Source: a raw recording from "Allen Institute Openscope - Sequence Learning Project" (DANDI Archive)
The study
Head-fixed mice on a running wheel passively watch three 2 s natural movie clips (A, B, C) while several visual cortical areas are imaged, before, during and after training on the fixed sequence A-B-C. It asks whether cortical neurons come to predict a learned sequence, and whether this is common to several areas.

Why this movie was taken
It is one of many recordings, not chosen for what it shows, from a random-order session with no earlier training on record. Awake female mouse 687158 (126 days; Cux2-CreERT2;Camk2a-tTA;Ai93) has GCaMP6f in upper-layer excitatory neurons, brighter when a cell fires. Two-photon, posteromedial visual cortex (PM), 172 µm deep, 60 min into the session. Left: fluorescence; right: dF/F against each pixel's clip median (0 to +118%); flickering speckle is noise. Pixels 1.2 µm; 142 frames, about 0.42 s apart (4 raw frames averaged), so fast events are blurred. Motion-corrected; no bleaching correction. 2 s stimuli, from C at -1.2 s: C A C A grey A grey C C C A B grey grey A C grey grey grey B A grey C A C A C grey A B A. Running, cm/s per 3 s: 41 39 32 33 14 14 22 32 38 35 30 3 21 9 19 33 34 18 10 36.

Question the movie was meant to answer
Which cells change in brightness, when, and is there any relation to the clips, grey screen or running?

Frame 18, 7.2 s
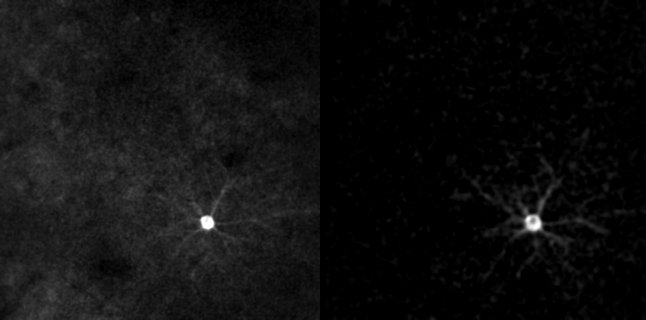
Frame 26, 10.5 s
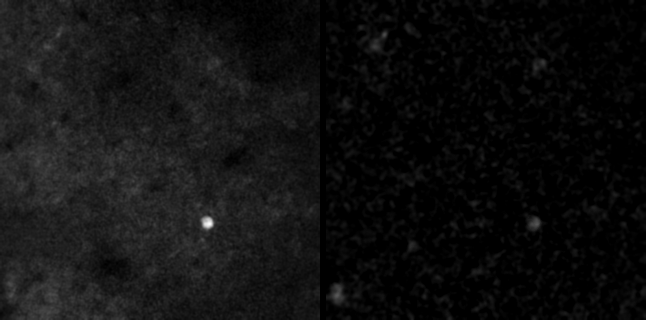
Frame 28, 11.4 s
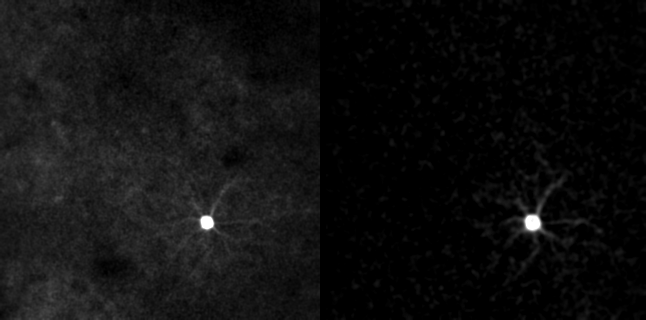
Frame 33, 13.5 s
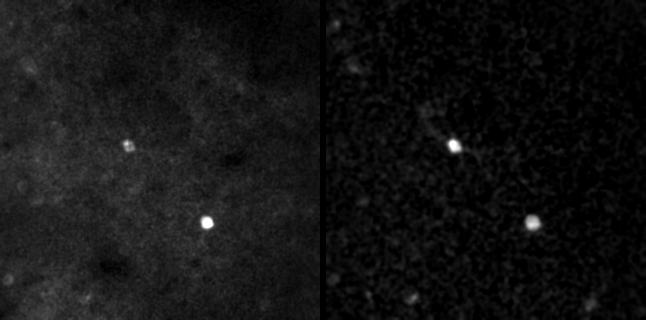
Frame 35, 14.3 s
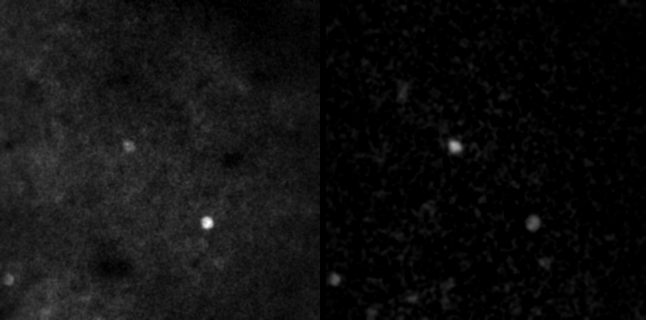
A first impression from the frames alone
One PM neuron bursts only while the clips are off, but skips the last grey stretch. Seen: every burst of this cell (7.2, 11.4, 23.1-23.6, 31.1, 36.2 and 42.1 s, plus a weaker one at 26.5 s) starts within grey. None starts in the long clip runs at 12.8-22.8 s or 42.8-52.8 s. Delay after grey begins runs from about 0.3 s to over 5 s, so a fixed offset response does not fit. The grey at 52.8-54.8 s fails while running slows. Inference: clips may suppress the cell, and grey may release it, with locomotion or arousal gating the release. An intrinsic burster with intervals of several seconds is a weaker alternative.

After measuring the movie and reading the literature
One PM neuron bursts only during blank screen
In one minute from a mouse's visual area PM, one unusually bright neuron fired seven bursts, all seven while the screen was blank grey and none during film clips; the same cell fired none in a one-minute clip the next day, when the mouse stood still, but whether running is needed is not established.

First, what is missing. The preference for grey is not replicated: of five other movies only one shows this cell, and there it is silent in grey. Fine running, pupil and clip luminance are not in the files. The running half of the reader's idea is weak by my own tests.

The core observation holds. A PM neuron with a bright resting soma lights up seven times in a minute, dendrites included. The soma clips at display white, so I timed bursts from dendrites: 7.15, 11.36, 23.14, 26.5, 31.1, 36.2 and 42.1 s. All 7 of 7 begin in grey, which fills 30% of the minute; none begins in 41.3 s of clips. Of 31 rotations of the stimulus list only the true one gives 7; the next best gives 3. A run-preserving shuffle gives p = 1.6e-4, and moving the cell's own intervals 3.5e-4. None of 22 other multi-event cells in the field prefers grey.

Processing is unlikely to have made this. Averaging four raw frames blurs onsets by about 0.4 s, and shifts of that size move one or two onsets out of grey, but cannot create the alignment. Clipping affects amplitude, not timing. The dF/F baseline was not used for timing. One plane hides distal input, and the one-minute excerpt limits everything to seven events. Shifts are at most 0.1 px, and neuropil falls rather than rises in grey, including at the failed grey of 52.8 s.

A simple offset response fits four bursts at 0.3-0.6 s but not second bursts 3.7 and 5.4 s into long greys. Running at 19 cm/s or more separates 7 bursts in 11.0 s of grey from none in 7.0 s, but the cut-off is post hoc: 20 cm/s gives 6 against 1, 25 gives 5 against 2, and interpolated speed p = 0.15.

Next day the same field was found (correlation 0.81) with the mouse still. The cell was silent through 12.5 s of grey, where a burst at a fifth of the first one's size would still be 6 sd and the largest signal was 2.7 sd. That fits gating, and equally drift or 500 sequence repeats. Elsewhere, one grey-active cell fired in a mouse that never ran, so no general running rule follows.

I conclude that this one cell is probably a blank-preferring excitatory neuron. Inhibition by clips and gating are inferred. Nearest known are STIM-OFF units, suppressed by images in all visual areas and more strongly modulated by running and pupil (PMC12094227); L2/3 Cux2 cells include low-contrast-preferring ones (PMC7591255). What remains new is an all-or-none example in one PM cell. The bright soma leaves an over-expressing cell possible.

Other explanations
1. Visual response to the clip-to-grey change (offset or luminance step). For: four of six grey onsets give bursts at 0.3-0.6 s. Against: second bursts 3.7 and 5.4 s into long greys, one at 1.3 s, one failure. 20% alone; a mixture is possible. Clip luminance untested.
2. Intrinsic burster unrelated to the screen. For: gaps of 3-6 s within active stretches. Against: interval shuffle p = 3.5e-4, unique alignment among 31 rotations. 3%. An intrinsic burster permitted by grey is not excluded.
3. Over-expressing or unhealthy cell, or epileptiform activity. For: brightest resting soma in the field, somatic decay about 1.7 s; 1 of 7 Cux2;Camk2a-tTA;Ai93 mice had aberrant events. Against: one cell, locked to the stimulus, dendrites decay in about 1 s. 7% as the cause of timing; an abnormal cell with a real visual drive is not excluded.
4. Light leak, motion or focus: neuropil goes down, shifts <=0.1 px, whole arbor lights. <1%.
5. Next-day silence caused by drift, 500 A-B-C repeats, or slight depth change rather than stillness: about 50%, cannot be separated with one clip.

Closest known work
Nearest: PMC12094227 (opened by passages). Visual-area units suppressed during images and up-modulated between images and at omissions (STIM-OFF clusters 4 and 5, cluster 4 step-like), including pyramidal cells, not image-specific, in all visual areas, more strongly modulated by running and pupil than STIM-ON cells. Same: quiet for images, active on blank, behavioural modulation. Differs: spikes, flashed images in a trained task, higher continuous rates. Left as new: only an example in GCaMP of all-or-none bursts through the arbor of one PM cell, 7 of 7 on grey, with possible dependence on running.
PMC7591255 (opened): V1, includes Cux2; L2/3 pyramidal cells mix low- and high-contrast preference; suppressed-by-contrast cells traditionally 1-5%; running boosts low-contrast responses of L2/3 pyramidal cells. Differs: gratings, V1, mostly VIP cells suppressed by contrast.
PMC5946730 (opened by passages): running has little overall but diverse effects on pyramidal activity at grey screen, V1.
PMC5030095 (opened by passages): effect of running on excitatory V1 cells depends on darkness, grey or gratings.
PMC5604087 (opened by passages): aberrant population events in Ai93 lines.
PMC11787536 (abstract only): omission signals in VIP and excitatory cells.

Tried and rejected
Soma trace for timing: clipped at white. Automatic onset detector missed the 23.1 s onset because its rise spans two frames; added by hand. Nine grey-preferring spots in the first scan were all parts of this one cell. Field-wide excess of grey-preferring cells: not significant, 6 vs 3.5, p = 0.17. Single candidates, uncorrected and selected for preference: V1 same mouse (255,91) p = 0.004 and (135,156) p = 0.001; PM another mouse (173,120) p = 0.015; V1 another mouse (266,149) p = 0.054, active in two greys with running. Against a general running rule: the PM cell (173,120) fired in greys at 1 and 9 cm/s, and cell (225,284) of rec_16015214 fired in grey in a mouse that never ran. Speed cut-offs other than 19 weaken the gate. Frame similarity as a fine running proxy: correlation 0.20 with binned speed, not used. Nuclear exclusion at burst onset: not supported.

